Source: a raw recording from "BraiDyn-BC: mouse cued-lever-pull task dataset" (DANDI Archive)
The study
25 mice were imaged over 15 sessions while learning to pull a lever with the right forelimb within 1 s of a tone and hold it for water. The collection was made to relate cortex-wide activity to movement and to behavioural change during learning.

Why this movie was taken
It is one recording of many, not chosen for its content: training day 1, awake, head-fixed, water-restricted male VGluT1-Cre::Ai162 mouse, 109 days old. GCaMP6s in excitatory neurons reports population calcium, not single cells, through intact skull. Left panel: blue-excited fluorescence, fixed contrast. Right: blue minus violet dF/F (brighter = more active; -5.8% to +23.1%, baseline each pixel's 25th percentile in the clip); some blood-flow signal remains on vessels. Olfactory bulbs top, visual cortex bottom, left hemisphere left. Excerpt 0-59.4 s, 199 frames, about 0.3 s each (9 raw frames averaged), so faster changes are blurred. Scale not recorded. Tones (0.2 s): missed at 3.9, 9.6, 15.4, 31.0 s; followed by a successful pull at 37.8, 44.8, 57.2 s. Water: 38.0, 45.5, 58.0 s. Pulls also occurred outside rewarded trials, mainly 17.8-25.9 s; licks 45.8-51.5 and 57.6-59.1 s. Load-sensor movement was highest at 18-24 and 46-48 s.

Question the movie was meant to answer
Does activity across dorsal cortex change around tones, pulls, water, licking or body movement, and if so where and when?

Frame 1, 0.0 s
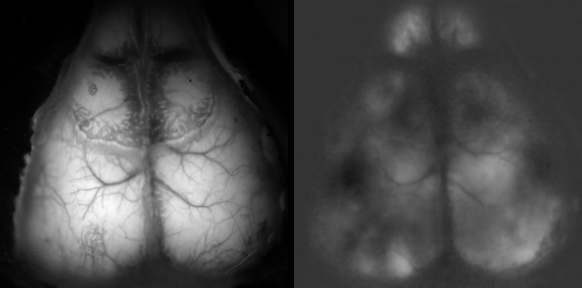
Excitatory neurons of the dorsal cortex and olfactory bulbs are being watched as populations: when VGluT1 cells fire, calcium enters and GCaMP6s brightens, with each spot pooling many cell bodies and processes, mostly from the upper layers. Frontal motor areas lie behind the bulbs, somatosensory areas behind and lateral to them, then retrosplenial cortex along the midline and visual cortex at the back. These regions are linked by long-range, callosal and thalamic loops, so in other mouse studies movement and arousal drive activity well beyond motor cortex. The experiment asks whether a tone, a forelimb pull, water or licking recruits these areas in a first-day learner, for whom the tone probably means little yet.

About 4 s before the first tone, the cortex is already active, in patches rather than uniformly. Both bulbs are raised, perhaps with breathing or sniffing. Medial somatosensory-parietal cortex is raised on both sides, more broadly on the right, as are posterior, probably visual, territories, while central frontal cortex and a left lateral sensory patch stay low. This looks like ongoing spontaneous or behavioural-state activity, not a task response. Dark branching lines are vessels, where residual blood signal limits interpretation.

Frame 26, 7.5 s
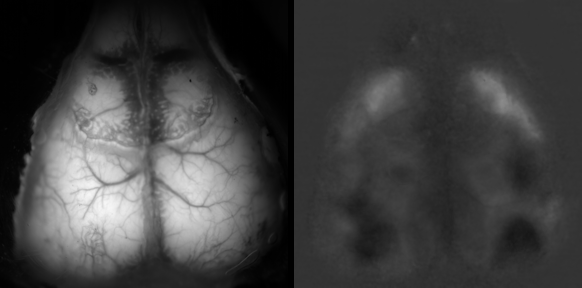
The excitatory network swings between widely shared states: both hemispheres surge together at 0.9, 2.4, 5.7-6.0 and 6.9-7.2 s, each time for about half a second to a second, with troughs between. At 2.4 s frontal, lateral and posterior-lateral, probably visual, cortex is strongly active, most in right posterior cortex (about 18%), while the medial somatosensory-parietal patches raised earlier are now close to baseline. By 3.6 s frontal and lateral populations have fallen about 5% below baseline on both sides. Such bilateral symmetry suggests callosal and thalamic coupling under a shared internal or arousal drive, then a lull in firing as calcium clears.

The missed tone at 3.9 s falls inside this trough, and activity stays low until about 4.5 s. Recovery then starts in patches and builds to the next surge about 2 s after the tone; since similar surges preceded any tone, it cannot be credited to it. By 7.5 s, paired anterolateral frontal crescents outlast the latest surge while posterior patches are low. No lick or pull is listed and body movement is below average.

The bulbs fluctuate over seconds, too slowly for individual breaths, so changing sniffing is more plausible.

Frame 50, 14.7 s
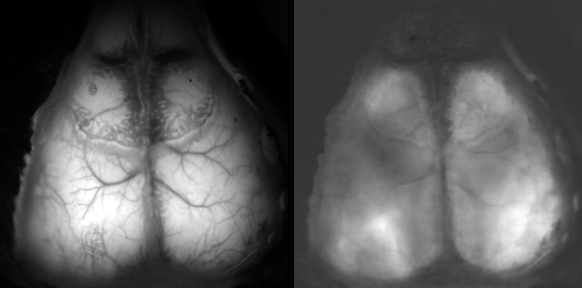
The cortex keeps surging in brief bursts about 1-2 s apart, each weighted to different areas. At 8.4 s the anterolateral frontal crescents, almost back to baseline at 7.8 s, reach about 16% while the medial somatosensory foci stay near baseline. At 9.3 s posterior, probably visual, populations lead (14% left, 20% right). At 10.5 s frontal populations surge again with posterior cortex at or just below baseline, so the crescents burst repeatedly rather than staying active.

The posterior surge is already strong before the missed tone at 9.6 s and mostly gone by 9.9 s, so it is not a tone response. From about 11.4 to 12.6 s most cortex is at or below baseline while the bulbs rise, so bulb and cortical activity are not locked together here.

After surges at 12.9 and, mainly frontal and lateral, 13.8 s, excitatory populations brighten across both hemispheres at 14.4-14.7 s, the largest surge so far, now including medial cortex. The uncorrected fluorescence rises almost as much, which favours calcium over subtraction error. It precedes the tone at 15.4 s and body movement is below average, so an internal rhythm is the likelier driver; in other work, large slow cortical fluctuations mark quiet waking (PMC6476345).

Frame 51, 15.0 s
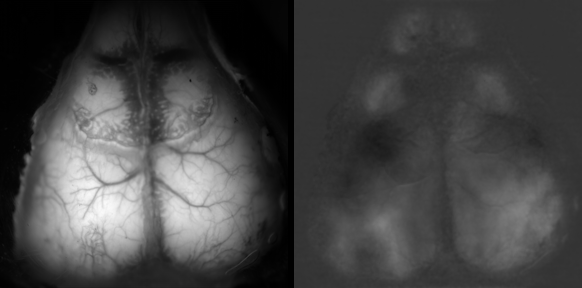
The near-global surge collapses within about 0.3 s, before the tone at 15.4 s, so neither its rise nor its end can be a tone response. Most frontal and medial cortex returns close to baseline, while paired anterolateral frontal patches and posterior-lateral, probably visual, populations stay moderately raised, more broadly on the right. A left lateral sensory patch drops below baseline. Excitatory firing has probably fallen back from a brief shared drive, leaving the regions where activity was already strong.

The fall is fast for GCaMP6s, which in other work usually takes several hundred milliseconds or more to decay, so firing must have stopped abruptly in many cells at once. The uncorrected fluorescence falls by the same 8% and the brain barely shifts, so subtraction error or movement explains little of it. Falls equally fast occur in another recording from this mouse, made two training days later without pulls, licks or strong movement, so this looks like a normal property of its surges.

The bulbs rise only slightly as the cortex falls.

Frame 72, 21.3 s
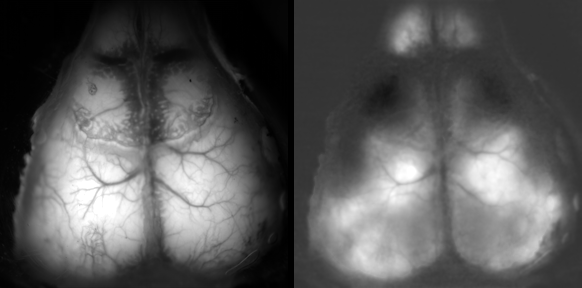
The cortex passes from a quiet trough into a sustained body-movement state. At 15.6-16.2 s, after the missed tone at 15.4 s, excitatory populations lie below baseline almost everywhere except right posterior patches. The fall began before the tone, so it is not clearly a response. A weak, diffuse recovery follows by 17.1 s.

By 17.4 s medial somatosensory-parietal populations, probably limb and trunk areas, are already strongly active on both sides (about 15%), some 0.4 s before the first listed pull at 17.8 s. They stay so to 21.3 s, reaching about 22%. This lead fits postural or limb movement, or a motor command, that precedes the measured pull. A right-forelimb command alone should favour the left hemisphere, yet the two foci are equally strong, so whole-body movement and its sensory feedback fit better. Posterior-lateral, probably visual, cortex is raised at 17.4 s, sags by 18.6 s and joins strongly again by 21.3 s, perhaps through arousal, while anterolateral frontal cortex stays below baseline, so activity is redistributed rather than simply raised. The brief surges of the first 15 s are no longer seen.

The bulbs rise too, perhaps with sniffing, dipping when pulling pauses near 18.9 s.

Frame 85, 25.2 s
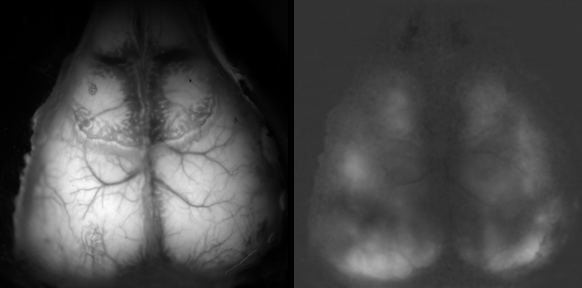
The movement state winds down as both lever pulling and body movement stop: medial somatosensory-parietal activity begins to fade at 22.2 s, when the long bout of pulling ends, and drops from about 20% to 5-6% by 24.6 s, as strong load-sensor movement ends near 24 s. Only brief pulls at 22.9 and 23.5 s interrupt the decline. The timing therefore fits limb and trunk movement and its feedback, but cannot separate these from the forelimb command. The left focus weakens first and the right persists (13% against 18% at 23.4 s), perhaps from uneven posture or limb use. A decline over about two seconds fits waning firing plus slow GCaMP6s decay, though blood flow may contribute.

Posterior, probably visual, populations peak at 21.9 s, most on the left, then decline with the foci but retain activity along the posterior edge, so they are only partly tied to the somatosensory areas.

The bulbs return to about baseline by 24.6 s, while frontal cortex recovers from its trough. By 25.2 s, frontal and lateral sensory populations, including a left lateral patch, are modestly active, possibly reflecting facial or whisker movement; no licks are listed.

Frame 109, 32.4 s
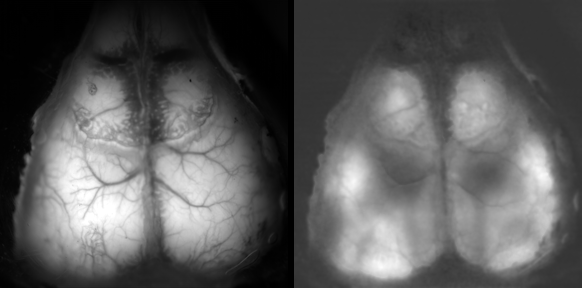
A brief surge accompanies an isolated pull at 25.9 s: at 25.8-26.1 s posterior, lateral and retrosplenial populations rise on both sides, most in left posterior cortex (16%), while the limb-trunk foci reach only about 5%. So a short pull does not recreate the sustained pattern seen during the long pulling bout. A small bulb rise follows.

The cortex then settles into a quieter, patterned state. Posterior-lateral, probably visual, populations drop below baseline by 27.6 s and rebound by 28.8 s. Paired lateral sensory and frontal populations stay active while the medial limb-trunk areas are quiet, the reverse of the pulling period. The lateral pair (13-17% at 29 s) probably includes whisker and face areas, so whisking or facial movement could drive it; no licks are listed.

The lateral pair sags to 8-10% around the missed tone at 31.0 s, then climbs again over the next second, and at 32.1-32.4 s frontal, lateral, posterior and midline populations surge together, sparing the medial somatosensory foci. Brighter raw posterior fluorescence supports calcium. A tone-triggered arousal response is possible, but the surge peaks more than a second later and similar surges came before earlier tones, so one coincidence cannot decide.

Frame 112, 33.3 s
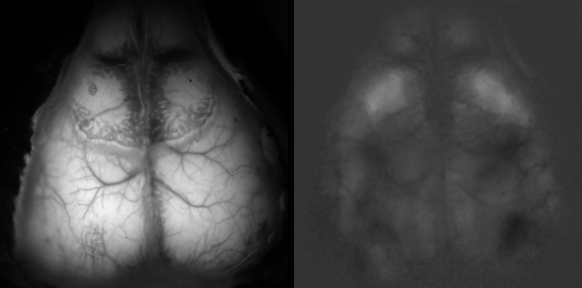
The surge is ending region by region rather than all at once. Posterior, probably visual, populations go first: they lose about two thirds of their activity by 32.7 s and the raw fluorescence there dims too; a right posterior-lateral patch is below baseline by 33.3 s. Lateral sensory cortex, probably whisker and face areas, fades more steadily, while anterolateral frontal cortex is still at its peak at 32.7 s. Both then fall sharply by 33.3 s. This staggered order suggests areas leaving a shared drive at different times, and a single whole-brain artefact would not easily produce it.

The anterolateral frontal crescents outlast the rest on both sides, as after the 14.7 s surge, so they look like persisting activity uncovered by the collapse. A brief pull at 32.8 s falls inside the collapse, after the surge had peaked. It may help to sustain frontal activity, but the crescents are about equal on the two sides, without the left bias a right-forelimb command alone would predict; no licks are listed. The bulbs rise by only about 1%. The missed tone is now over 2 s past, and this decline gives no further evidence that it drove the surge.

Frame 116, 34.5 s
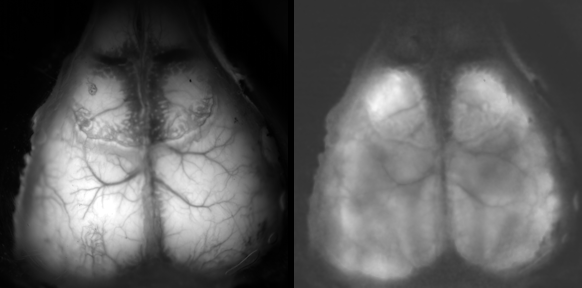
The cortex swings from a regional trough into another near-global surge. Lateral sensory populations, probably whisker and face areas, sink well below baseline on both sides by 33.9 s, while the anterolateral frontal crescents hold and retrosplenial and medial posterior cortex stays slightly raised. This symmetrical, selective trough suggests reduced firing in linked sensory loops, with blood signal perhaps deepening it.

The trough is easing by 34.2 s, and by 34.5 s excitatory populations are raised almost everywhere, most in left anterolateral frontal cortex (about 19%) and least in a right medial somatosensory patch. GCaMP6s can rise this quickly when many cells fire together, and the uncorrected fluorescence rises 7-11% in every region, so calcium rather than subtraction error accounts for most of it.

The surge comes about 2 s after the last, more than 3 s after the missed tone and 3 s before the next. Body movement is at or below average and the last brief pull is 1.7 s past. It therefore favours recurring internal state changes over a tone response or gross movement, although small facial movements are not recorded. The bulbs barely change.

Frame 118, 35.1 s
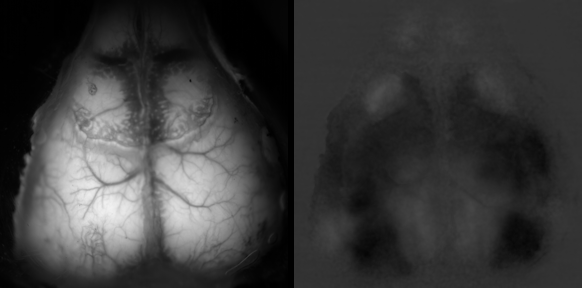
The second surge collapses into another regional trough within about 0.6 s. By 34.8 s posterior-lateral, probably visual, patches and the medial somatosensory foci are already among the low points on both sides, while anterolateral frontal and far-lateral cortex keep more activity. By 35.1 s the posterior-lateral patches and lateral sensory cortex, most widely on the right, lie well below baseline. Retrosplenial and medial posterior cortex stays near or slightly above it, and the frontal crescents remain weakly raised.

This resembles the sequence after the 32.4 s surge, so the same linked areas seem to enter and leave a shared drive, as they did about every 1-2 s before the long pulling bout. With no tone or reward near and body movement below average, internal state fluctuation is the likelier cause; unlisted facial rhythms such as whisking remain possible. The uncorrected fluorescence falls just as far as the corrected signal and the brain barely shifts, so subtraction error or movement is not needed to explain the speed; many cells probably stop firing together.

The bulbs barely change.

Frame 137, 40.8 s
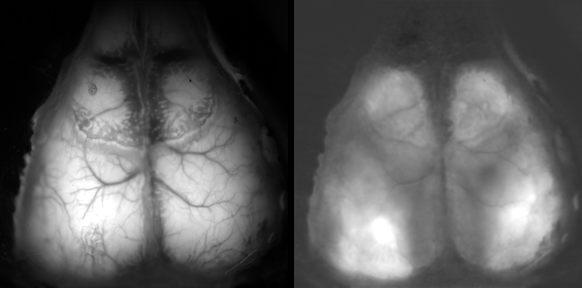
The cortex goes through the first rewarded trial on top of its recurring surges. Frontal populations surge at 36.0 s and again at 36.9 s, the second time with both medial somatosensory-parietal foci, probably limb and trunk areas (8-9%), and a band behind them. This precedes the tone, so posture or movement leading into the pull may contribute.

At the 37.8 s tone, frontal and lateral cortex is in a trough that began by 37.5 s. The lever moves and water arrives 0.2 s later. By 38.4 s, during a second brief pull, frontal cortex, both medial foci (9% left, 6% right) and the bulbs (7% left) have risen, and they fall back by 39.3 s. This could be a response to tone, pull or water, which coincide, or the next surge in the series, since it is no larger than the one before the tone. No licks are listed, so the mouse may not have noticed the water.

A frontal-lateral surge accompanies another pull at 39.6 s, the frontal crescents linger, and posterior-lateral, probably visual, populations surge by 40.8 s, with brighter raw fluorescence. A delayed reward effect is possible, but these surges keep the 1.2-1.5 s spacing seen without reward.

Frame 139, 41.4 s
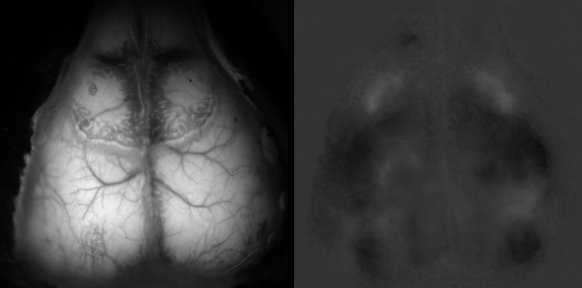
The latest in a run of surges collapses within 0.6 s, again ending in a patterned trough rather than uniform quiet. Since 32.4 s the cortex has surged seven times, mostly 0.9-1.5 s apart. Excitatory activity fades everywhere by 41.1 s, but posterior-lateral, probably visual, populations remain the most active. Lateral sensory cortex is already low on the left, as is the right medial somatosensory focus. By 41.4 s lateral sensory cortex, probably whisker and face areas, and a compact posterior patch lie below baseline on both sides, while a right posterior-lateral strip stays slightly raised.

Posterior areas dropped out early after the surges at 32.4 and 34.5 s but hold on longer here, so that order is not fixed. The anterolateral frontal crescents persist again, weakly, as after several earlier surges. The uncorrected fluorescence drops by as much as the corrected signal, so the fast fall mainly reflects less calcium, not subtraction error.

The bulbs barely change. No tone, water, pull or lick coincides and body movement is about average, so internal state or unlisted facial movement remains likelier.

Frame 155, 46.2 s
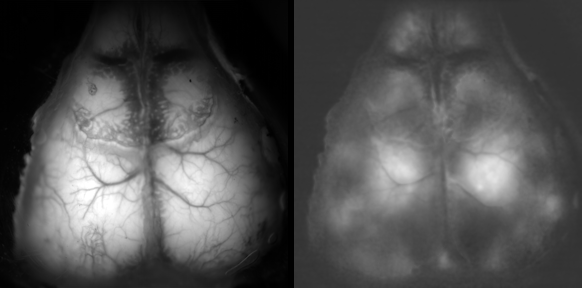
The cortex moves from internally paced surges into a movement-and-reward state. At 42.3 s, well before the tone, frontal and right lateral sensory populations surge while medial parietal and posterior areas stay low, then collapse by 42.9 s. The anterolateral crescents do not outlast this surge but return almost alone at 43.5 s (11%), so they can burst independently. By 44.4 s frontal and lateral cortex is below baseline again.

Moderate frontal and lateral activity rises from this trough at 44.7-45.0 s, within the sample that contains the 44.8 s tone. A tone response and the next surge in the series, due at about this time, cannot be separated. By 45.3 s frontal activity fades while the bulbs brighten, perhaps with sniffing.

At 45.6 s, with the pull and water at 45.5 s and around the first lick contact, the medial somatosensory-parietal foci jump to 11% on both sides, and reach 18-19% by 46.2 s. As at 18 s, this coincides with high load-sensor movement, so limb and trunk feedback is likelier than a right-forelimb command; reward arousal may add. The crescents are only modestly active despite licking, weakening an orofacial interpretation. Bright vessel edges along the midline suggest blood or motion contributes.

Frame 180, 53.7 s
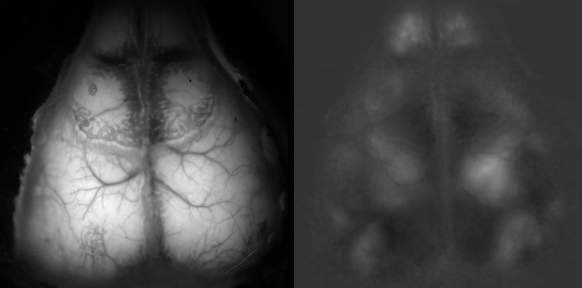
Excitatory populations in the limb-trunk areas go through two bouts, both around lever pulls, with a posterior phase between. The medial somatosensory foci stay strong to 47.4 s, spreading anterolaterally, then fade as pulling and the high load-sensor movement end near 48 s.

As they fade, posterior-lateral, probably visual, populations surge on both sides at 48.9-49.2 s (15-18%), collapse by 49.8 s, and surge again at 50.4 s, most on the right (19%). The raw fluorescence brightens there too. Frontal and limb areas do not join, so these are regional events. No tone, pull, water or lick contact is recorded during them, so arousal after movement, gaze or visual input are the likelier drivers.

The foci rise again from 51.6 s and are strong by 52.5 s, with the same small lateral patches, suggesting one linked sensorimotor network is re-engaged. A lick contact at 51.5 s and a pull at 51.9-52.4 s accompany this, and the rise begins about 0.3 s before the pull, though body movement is only slightly above average. The right focus outlasts the left in both bouts, despite the right-forelimb task. Lick contacts are too sparse to test whether drinking drives activity.

The bulbs stay raised even while cortex is quiet, perhaps reflecting sustained sniffing.

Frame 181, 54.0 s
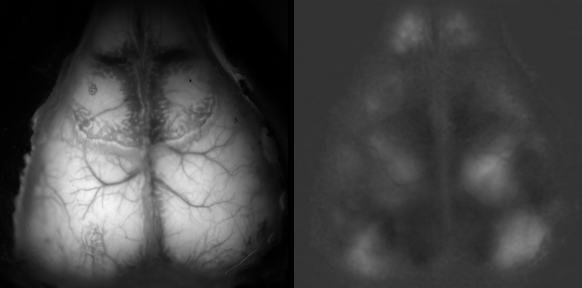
Excitatory populations in posterior-lateral, probably visual, cortex are now being recruited more strongly while the limb-trunk areas wind down. On the right, activity was strongest along the medial side of the visual territory at 53.7 s, and within 0.3 s it fills nearly the whole patch, including its lateral part. The left patch brightens too, but less. Meanwhile the medial somatosensory foci dim only slightly and keep their shape, a slow fade that fits waning firing plus GCaMP6s decay.

Opposite changes in neighbouring areas make a uniform motion or subtraction error unlikely, though the raw fluorescence barely changes, so it adds little support. Medial posterior cortex stays low, so this is a regional event, not another near-global surge. With no tone, water or lick near, probable drivers are arousal after a small movement, or a change in visual input or gaze. The bulbs stay raised, little changed.

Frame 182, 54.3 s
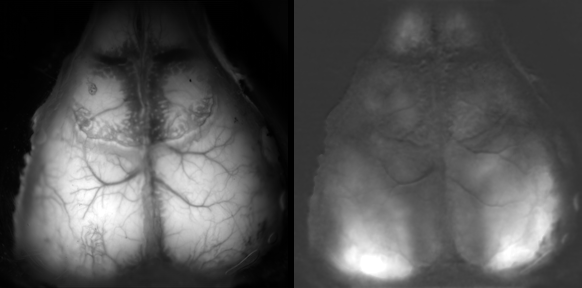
Posterior excitatory populations surge within 0.3 s, turning the regional visual event into a broad posterior one. Posterior-lateral, probably visual, cortex is now very strongly active on both sides (about 19%). Its peak lies along the back edge, and activity extends forward through lateral and parietal cortex, especially on the right. The left, weaker at 54.0 s, now equals or exceeds the right, so a shared bilateral drive such as arousal or a global visual change fits better than a one-sided input. Frontal cortex hardly changes, retrosplenial cortex rises modestly, and the bulbs dim slightly.

The limb-trunk foci lose their separate shape, the left merging into its surroundings and the right surviving as a faint streak. Their activity holds at about 4% and 8%, however, so they are being masked by rising neighbours rather than switching off.

The uncorrected fluorescence brightens by 9-12% in the visual patches, which supports calcium. Sharp vessel lines and outlined tissue edges reveal a slight brain shift, too small and local to explain a broad regional rise. No tone, pull, water or lick coincides.

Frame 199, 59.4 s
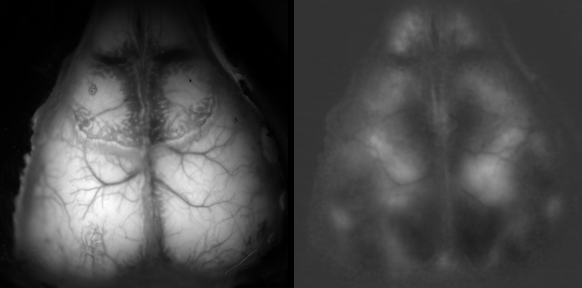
The cortex drops out of the posterior surge, then re-engages the limb-trunk network during the third rewarded trial. By 55.2 s posterior-lateral, probably visual, populations are near baseline, with a small rebound at 55.5-56.1 s, while retrosplenial cortex stays mildly raised. The right medial somatosensory focus is visible again as a separate patch. The bulbs peak at 55.5-56.1 s and fade before the tone, possibly with a change in sniffing.

Lateral sensory patches, stronger on the left, are weakly active from 56.7 s, before the 57.2 s tone, and strengthen after it. By 57.6 s, as licking starts, activity is broadly raised, including both medial foci (8-10%); bright vessel edges suggest motion adds to it. This begins before the pull and water at 58.0 s, so neither started it, but tone and lick onset cannot be separated. The foci are near 12-15% by 58.2 s, with the frontal crescents also active, and only slightly weaker at 59.4 s.

The foci also rose strongly around the other licked reward, but only to 6-9% around the unlicked one. Movement or arousal around collecting water may therefore strengthen them. Since they also appear without reward, and on both sides, they are not specific to reward or the right-forelimb pull.

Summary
Excitatory neurons across dorsal cortex act as linked populations whose pooled firing GCaMP6s reports, probably coordinated by callosal, thalamic and arousal systems. The network moved among three recurring patterns.

First, brief near-global or frontal-lateral surges, mostly 0.4-1 s wide, recurred at about 0.9, 2.4, 5.7-6.0, 6.9, 8.4, 9.3, 10.5, 12.9 and 14.7 s, and again at 32.4, 34.5, 36.0, 36.9, 38.4, 39.6, 40.8, 42.3 and 43.5 s. Most came 0.9-2 s apart. They collapsed into patterned troughs, sometimes leaving anterolateral frontal activity, and gave way to sustained activity during the long pulling bout.

Second, medial somatosensory-parietal populations, probably limb and trunk areas, became strongly active on both sides at 17.4-23 s, 45.6-48 s, 52-53 s and 58-59.4 s, and moderately at 36.9 and 38.4 s. Anterolateral frontal cortex was suppressed during the first bout but mildly active in the later ones.

Third, posterior-lateral, probably visual, populations varied partly independently, peaking at 21.9, 26.1, 28.8, 40.8, 48.9-49.2, 50.4 and 54.3 s.

The bulbs fluctuated over seconds, higher during movement but not locked to the surges. Uncorrected fluorescence follows the surges almost one for one and the brain barely shifts, so they are not products of subtraction or gross motion, though blood signal remains on vessels.

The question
Partly. The clearest link is with body movement and pulling: the bilateral limb-trunk foci follow the load sensor closely over 2 s windows (correlation 0.8-0.9), and each strong bout includes pulls. Foci rose about 0.3-0.4 s before the listed pulls at 17.8 and 51.9 s, and with the pull and water at 45.5 s. Brief isolated pulls (25.9, 32.8 s) produced little focal activity. Pulls showed no consistent left-hemisphere bias. Missed tones evoked no consistent response: 3.9 and 15.4 s fell in troughs or falling activity, 9.6 s during a surge already under way, and 31.0 s over a second before one. Activity rose within a second of all three rewarded tones, but twice from a trough when the next recurring surge was due. At 57.2 s the rise began before pull and water. The foci were strong around both licked rewards and weaker (6-9%) around the unlicked one. Lick contacts were too few between 46.8 and 51.5 s to test drinking. With three rewarded trials, tone, pull, water and lick effects cannot be separated, 0.3 s averaging could hide brief responses, and one excerpt cannot address learning.

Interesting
1. Surges recurred every 1-2 s while movement was low to average. Similar, larger surges occur in another recording of this mouse, two training days later, with no pulls or licks and little movement, so gross movement, reward and licking are not required. Synchronized quiet-waking fluctuations (PMC6476345) are the likeliest explanation; whisking, or the abnormal brief events seen in some GCaMP6 lines (PMC5604087), need excluding. I am fairly sure they recur, but unsure of the cause or any strict rhythm. Test with pupil and face video, full-rate data and local field potentials.

2. The right medial somatosensory focus outlasted the left (23.4, 48.6, 53.4 s), despite a right-forelimb task, although peak size and area were similar. Left-limb bracing, asymmetric posture or uneven optical access could explain it. I am moderately sure of the asymmetry, but not its cause. Test with paw tracking, limb-stimulation maps and more animals.

3. Compact lateral patches accompanied the foci in every strong bout (about 20-23.7, 46-48, 52-53 and 58.5-59.4 s). They might be secondary somatosensory or auditory areas within one sensorimotor network. I am fairly sure of the pairing, but not their identity. Test with atlas registration, touch and sound mapping, and correlations across sessions.

